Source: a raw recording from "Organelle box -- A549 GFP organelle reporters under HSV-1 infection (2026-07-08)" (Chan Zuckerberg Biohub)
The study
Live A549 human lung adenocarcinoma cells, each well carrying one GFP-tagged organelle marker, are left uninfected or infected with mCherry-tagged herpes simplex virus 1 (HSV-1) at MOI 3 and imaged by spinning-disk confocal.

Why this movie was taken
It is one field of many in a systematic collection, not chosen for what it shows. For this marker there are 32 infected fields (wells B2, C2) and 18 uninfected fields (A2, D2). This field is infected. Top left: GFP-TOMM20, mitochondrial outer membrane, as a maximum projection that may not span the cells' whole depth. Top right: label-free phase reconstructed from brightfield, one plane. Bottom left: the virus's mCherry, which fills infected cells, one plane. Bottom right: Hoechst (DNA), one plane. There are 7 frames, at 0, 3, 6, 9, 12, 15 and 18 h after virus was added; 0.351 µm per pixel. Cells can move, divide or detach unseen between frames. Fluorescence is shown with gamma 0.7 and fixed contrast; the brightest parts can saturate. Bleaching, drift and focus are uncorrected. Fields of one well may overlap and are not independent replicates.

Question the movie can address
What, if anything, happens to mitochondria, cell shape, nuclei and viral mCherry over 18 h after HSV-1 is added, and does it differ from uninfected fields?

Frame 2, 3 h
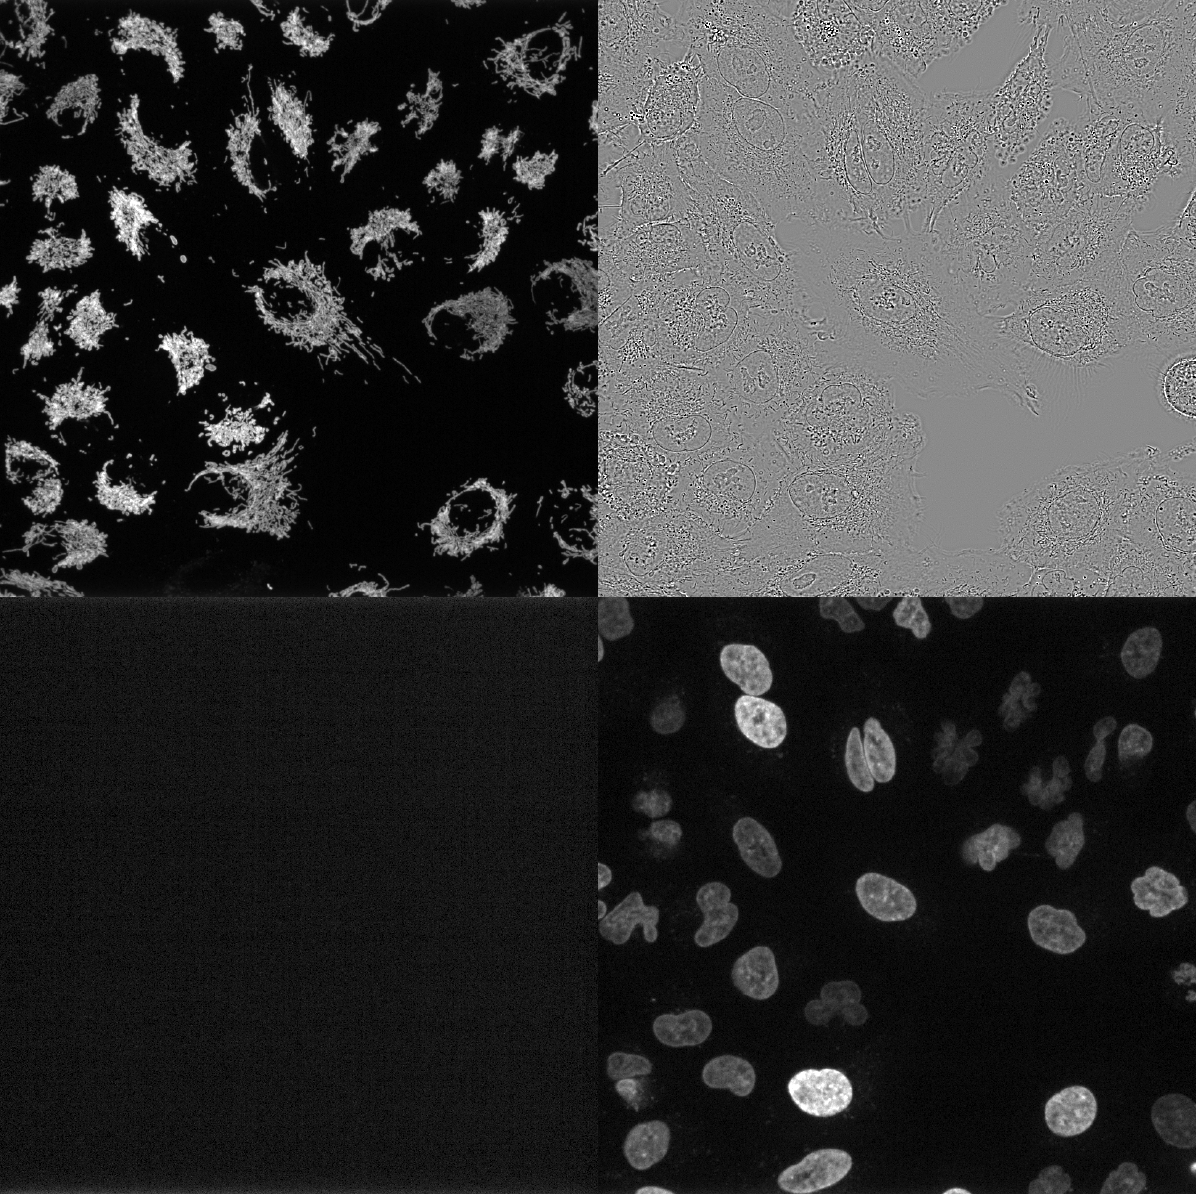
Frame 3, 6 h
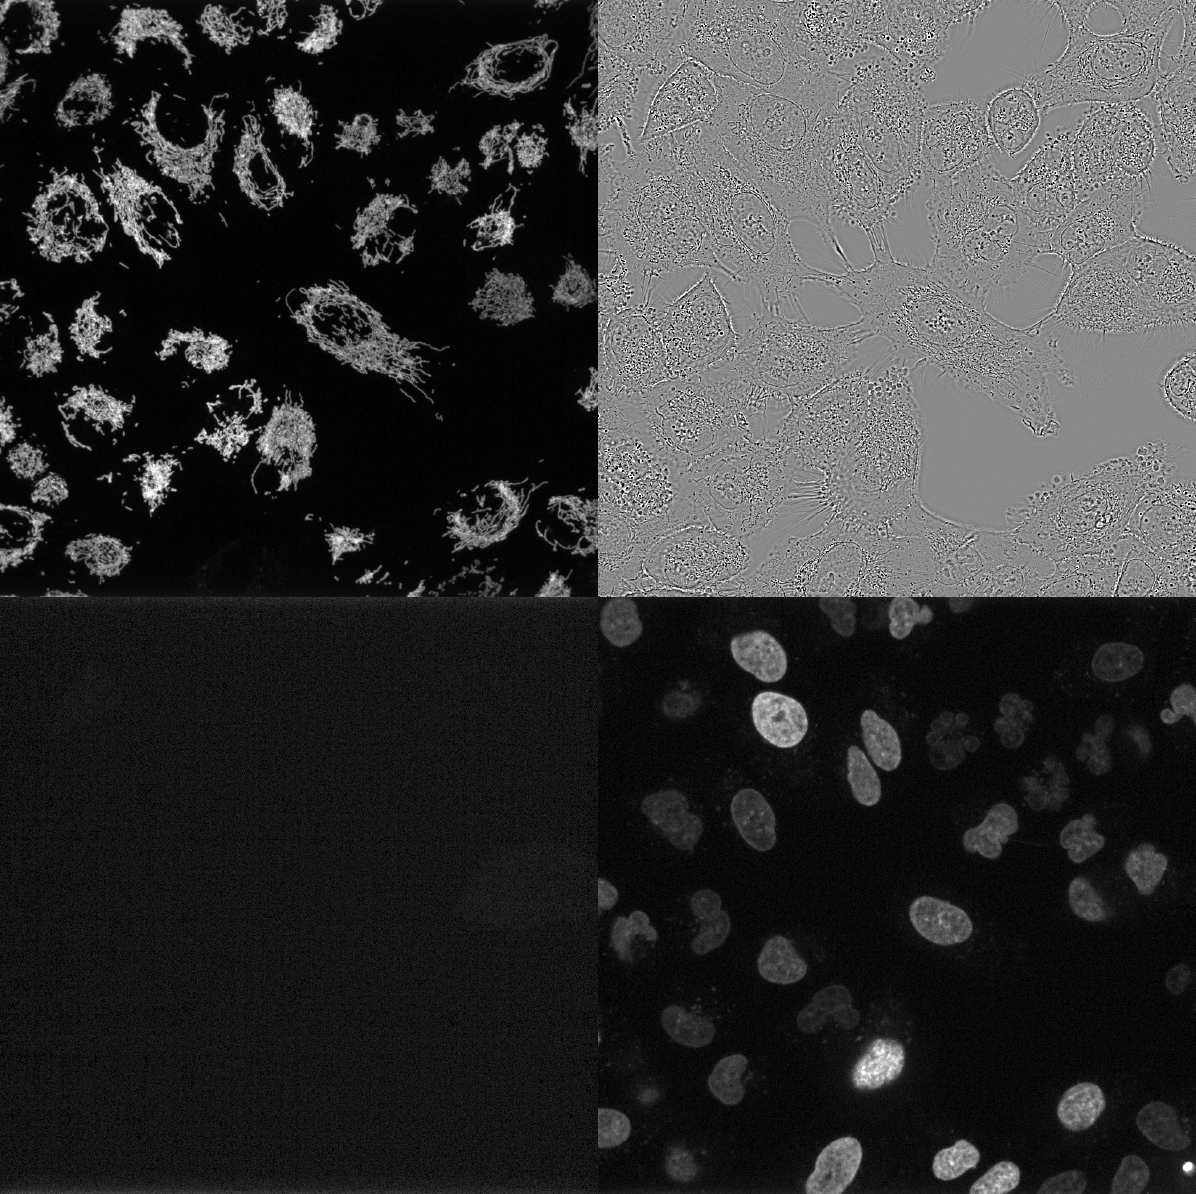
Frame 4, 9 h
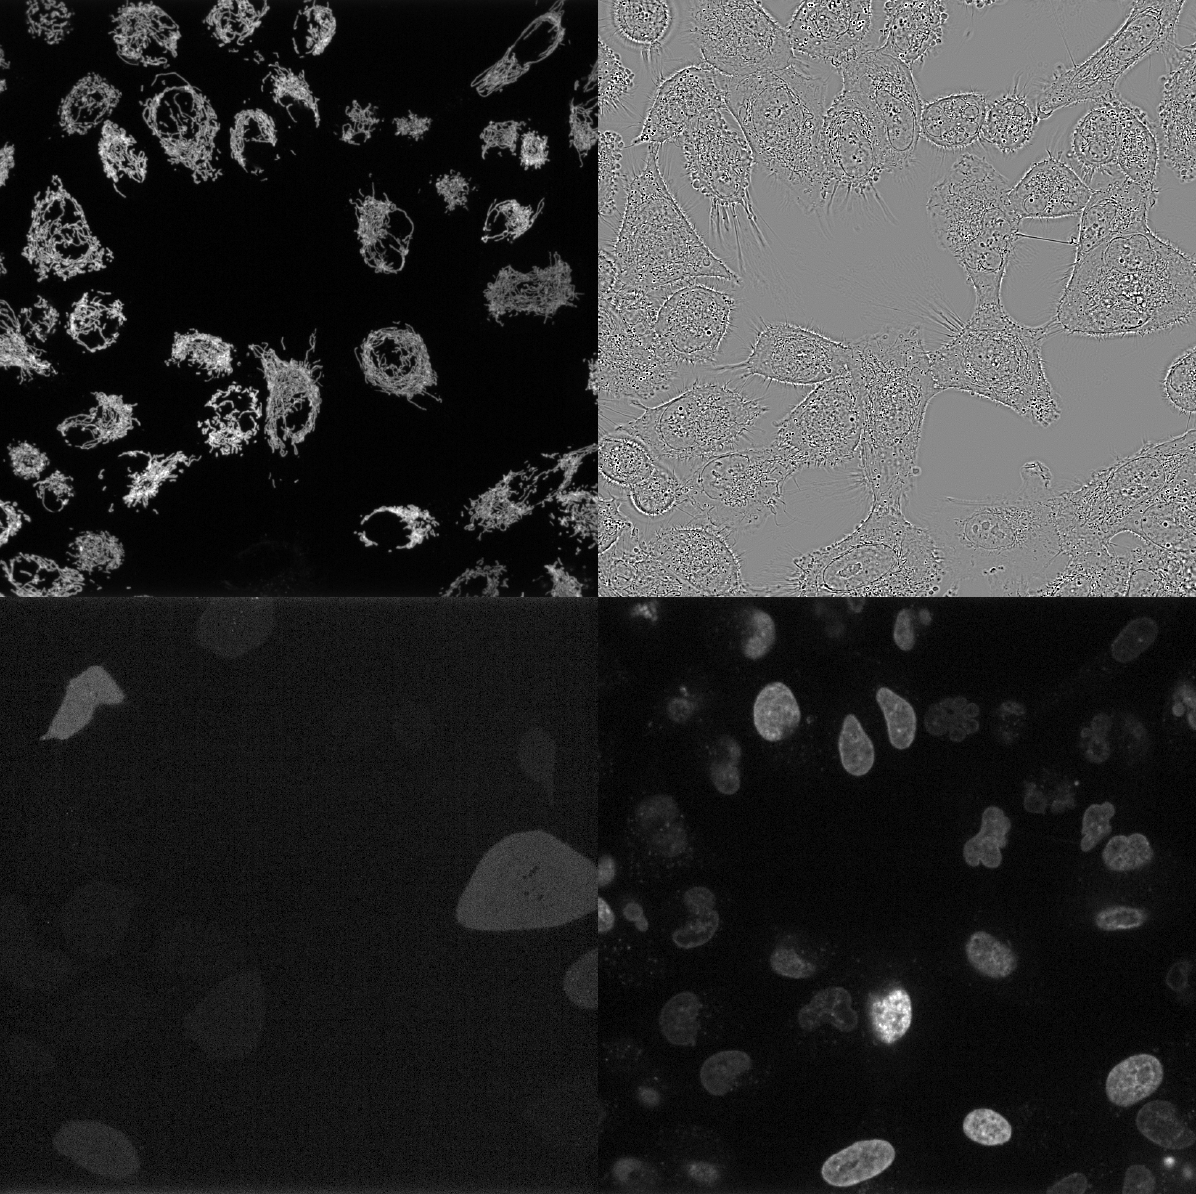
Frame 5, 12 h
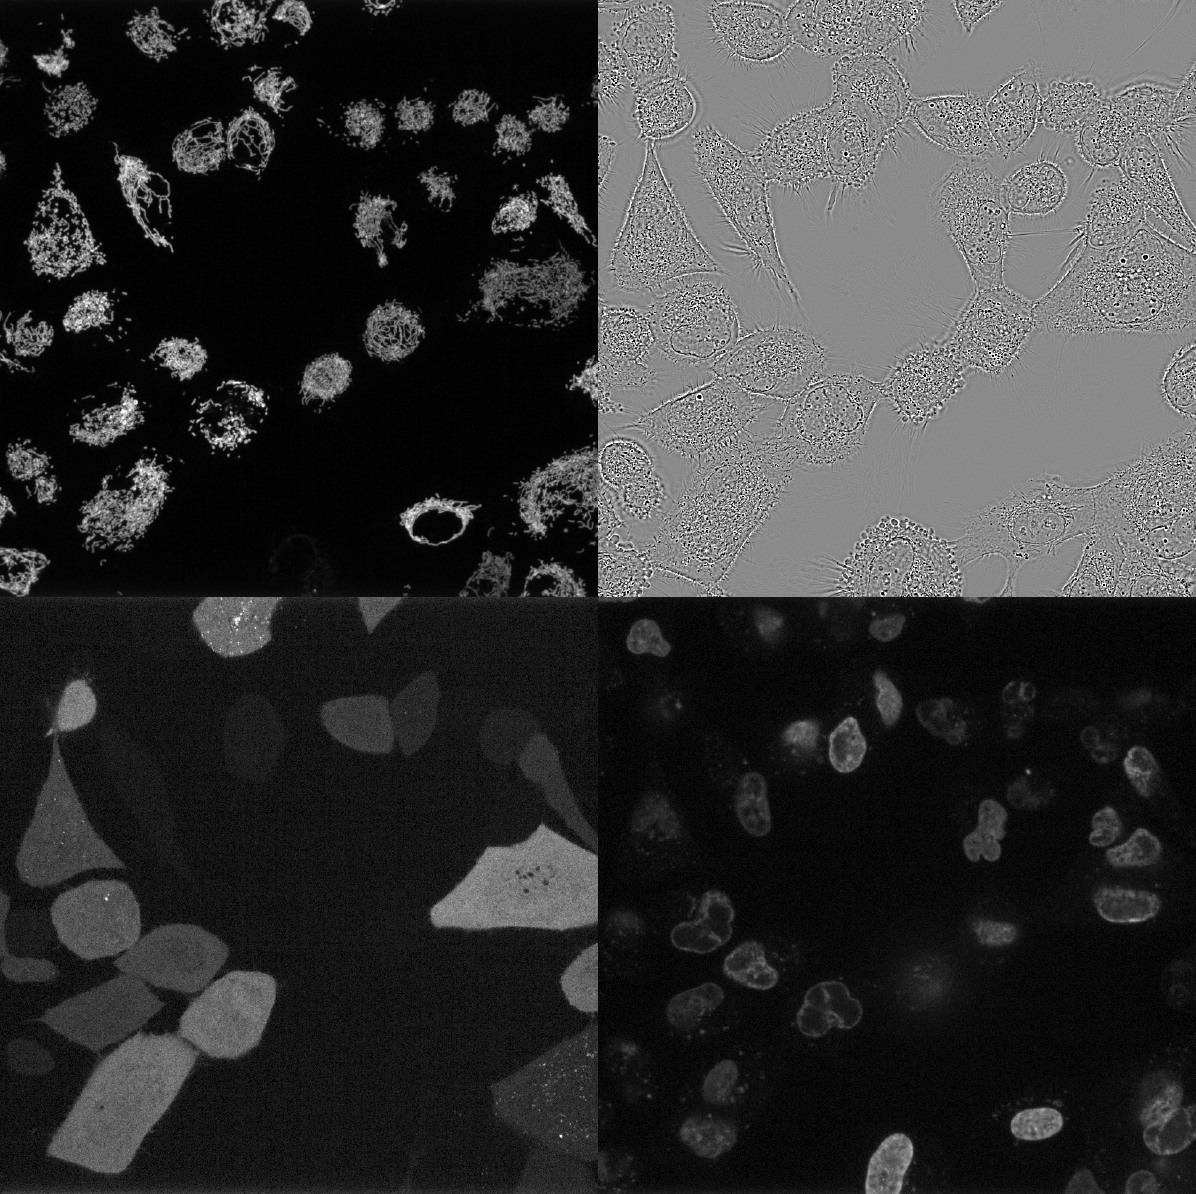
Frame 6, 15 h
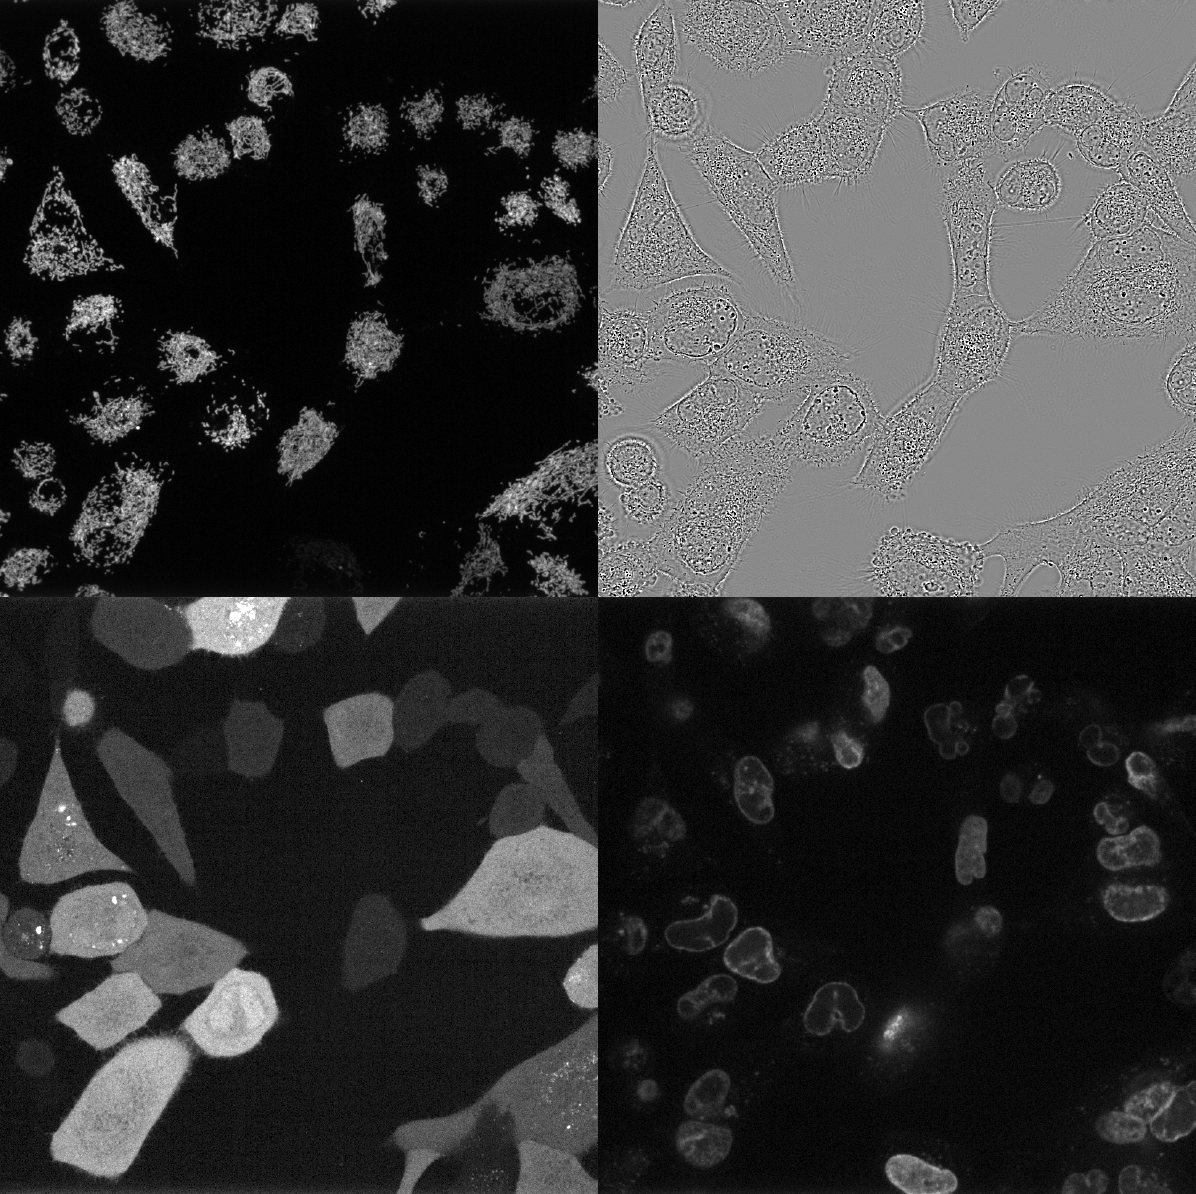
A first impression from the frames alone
Probable cell fusion at three places, with mitochondria and viral mCherry pooled. Seen: neighbours that start with separate nuclei and mitochondrial masses later share even mCherry and joined mitochondria. At lower right, an mCherry-dark cell with a tight mitochondrial ring at 12 h is replaced by a positive lamella and three grouped nuclei at 15 h. Established: HSV-1 glycoproteins can drive fusion, but extensive fusion is usually linked to syncytial strains or particular hosts. Inference: some cells become mCherry-positive by cytoplasmic mixing, so counts of positive cells would overstate new infection.

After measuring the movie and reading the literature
Herpes-infected lung cells appear to fuse together
In one field of lung cells given herpes simplex virus, two pairs of separate cells, and less surely a third group, appear to become single bodies with several nuclei and shared viral red protein, most likely by fusing.

First, what could not be tested: there is no membrane label, frames are 3 h apart, the virus strain is unstated, and the mCherry test cannot be run in uninfected cells. Fusion here is the best reading of pictures, and its viral cause is inferred.

Herpes simplex virus carries membrane-fusion proteins, but infected cells seldom fuse with most strains (established; PMC5962101). In this field, two of three named sites look like clear exceptions. At the right, two cells with separate mitochondria at 6 h share one outline from 9 h, with mCherry within about 2-11% at the two nuclei through 18 h. At the lower left, a red cell and a dark cell separated by a gap at 9 h become one body at 12 h, red at both nuclei (248 and 218), and stay so to 18 h.

The lower-right site is weaker. A dark cell at 12 h is replaced at 15 h by a red lamella and a third nucleus beside two others. The lamella matches the body in level, but joins it by a narrow neck and scores like a boundary between separate cells; the third nucleus is about 20% dimmer in mCherry. A moving cell remains possible.

I then asked whether touching infected cells give the same picture. The two clear bodies showed no internal mCherry boundary in 7 of 7 readings; neighbours judged separate did so in 2 of 33, and none of 12 pairs in two consecutive frames. The points were mine and not blind, and two 'separate' pairs are uncertain. Equal brightness alone fails: some separate cells match by chance.

Two of three other infected fields hold bodies passing the same test, one in each well; another body narrowly failed, and one passing body is uneven at 18 h. In two uninfected fields I identified no lost cell edge, but one has a lasting binucleate cell and two groups in which nuclei and mitochondria come together. Multinucleate counts without a membrane would therefore mislead, and the maximum projection could itself make mitochondria look joined.

Two parts of the first reading are narrowed. At the lower left mitochondria join but keep unequal GFP, 2.0 falling only to 1.6. And inflated counts of infected cells are possible, not shown: onset normally varies by over 3 h (PMC5671993).

HSV-1 fusion is known and strain-dependent (PMC10675736, PMC12499918). What remains is a live example in A549 with a mitochondrial marker, useful mainly as a warning for per-cell analysis. Minute-scale imaging with a membrane label would settle it.

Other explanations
1. Two infected cells tightly apposed with similar mCherry, about 0.1 at each of the two clear sites. For: chance matches happen (main body/354; C2_5 419). Against: no boundary in 7 of 7 readings versus 2 of 33 for separate neighbours; phase edge lost.

2. Failed division or pre-existing binucleate cells, below 0.05 at these sites. For: a binucleate cell persists in uninfected A2_0. Against: the nuclei began in separate cells.

3. Lower right: ring cell moved or detached and the red body spread over its place, with a third nucleus from elsewhere or overlapping, about 0.25-0.3. For: 10-12 px neck, score 0.055, weaker third nucleus, 3 h gap. Against: lamella lies on the ring cell's footprint and the two lower nuclei are still seen separately.

4. Daughters or neighbours crowding together without infection, below 0.05 at the clear sites. For: in A2_0 two cells' mitochondria join at 15 h, and two nuclei become three clustered nuclei in one mitochondrial mass at 12-18 h, probably after a division. So nuclei and mitochondria alone cannot prove fusion.

5. Display or projection artefact: GFP is a maximum projection and can make overlapping networks look joined, so joined mitochondria are weak evidence. mCherry, phase and Hoechst are single planes and are not produced by projection, but a thin overlap or a membrane outside the plane could be missed. Gamma was inverted and values were below saturation; no averaging or excerpting made the change.

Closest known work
Nearest: PMC5962101 (opened, passages). HSV-1 KOS and strain 17 in Vero; says cell fusion rarely occurs in HSV-1 infection; salubrinal raises nuclei in syncytia to about 50% by 18 h. Same: HSV-1, MOI 0.5-3, 12-18 h. Differs: Vero, fixed, drug-induced. Left as new: live sequences of small untreated fusions in A549 with a mitochondrial marker.

PMC10675736 (opened, passages): isolate HB94 forms many syncytia, HN19 only a little, in Vero at MOI 0.01, 24 h. A549 are listed but the syncytium assay was in Vero.

PMC12499918 (opened, passages): syncytial variants arise on Vero passage, so a stock could carry them.

PMC13556964 (opened, passages): review; clinical isolates rarely syncytial, syncytial mutants easily isolated.

PMC11166935 (opened, passages): live SARS-CoV-2 syncytia with clustered nuclei and moving mitochondria; other virus.

PMC5671993 (opened, passages): mCherry HSV-1 time-lapse in Vero; onset varies by over 3 h; no cell fusion in passages read.

PMC11045090 (not opened; abstract opening only): HSV-1 remodels mitochondria.

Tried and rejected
Equal mCherry as sole criterion: separate neighbours pass it. Automated watershed of mCherry bodies: merges separate neighbours, so no multinucleation rate is given. Hoechst pair counting: A549 nuclei here are often lobed. Hoechst identity of the third nucleus: segmentation merged touching nuclei. C2_5 pairs: 419 rejected on its 18 h step; 427 and the B2_10 pair (0.03, 0.03 and 0.03, 0.025) undecided though listed as separate. C2_5 body 80 read 0.85 at 15 h in a check with an ROI near the body's edge; repeated inside the body it read 0.05.

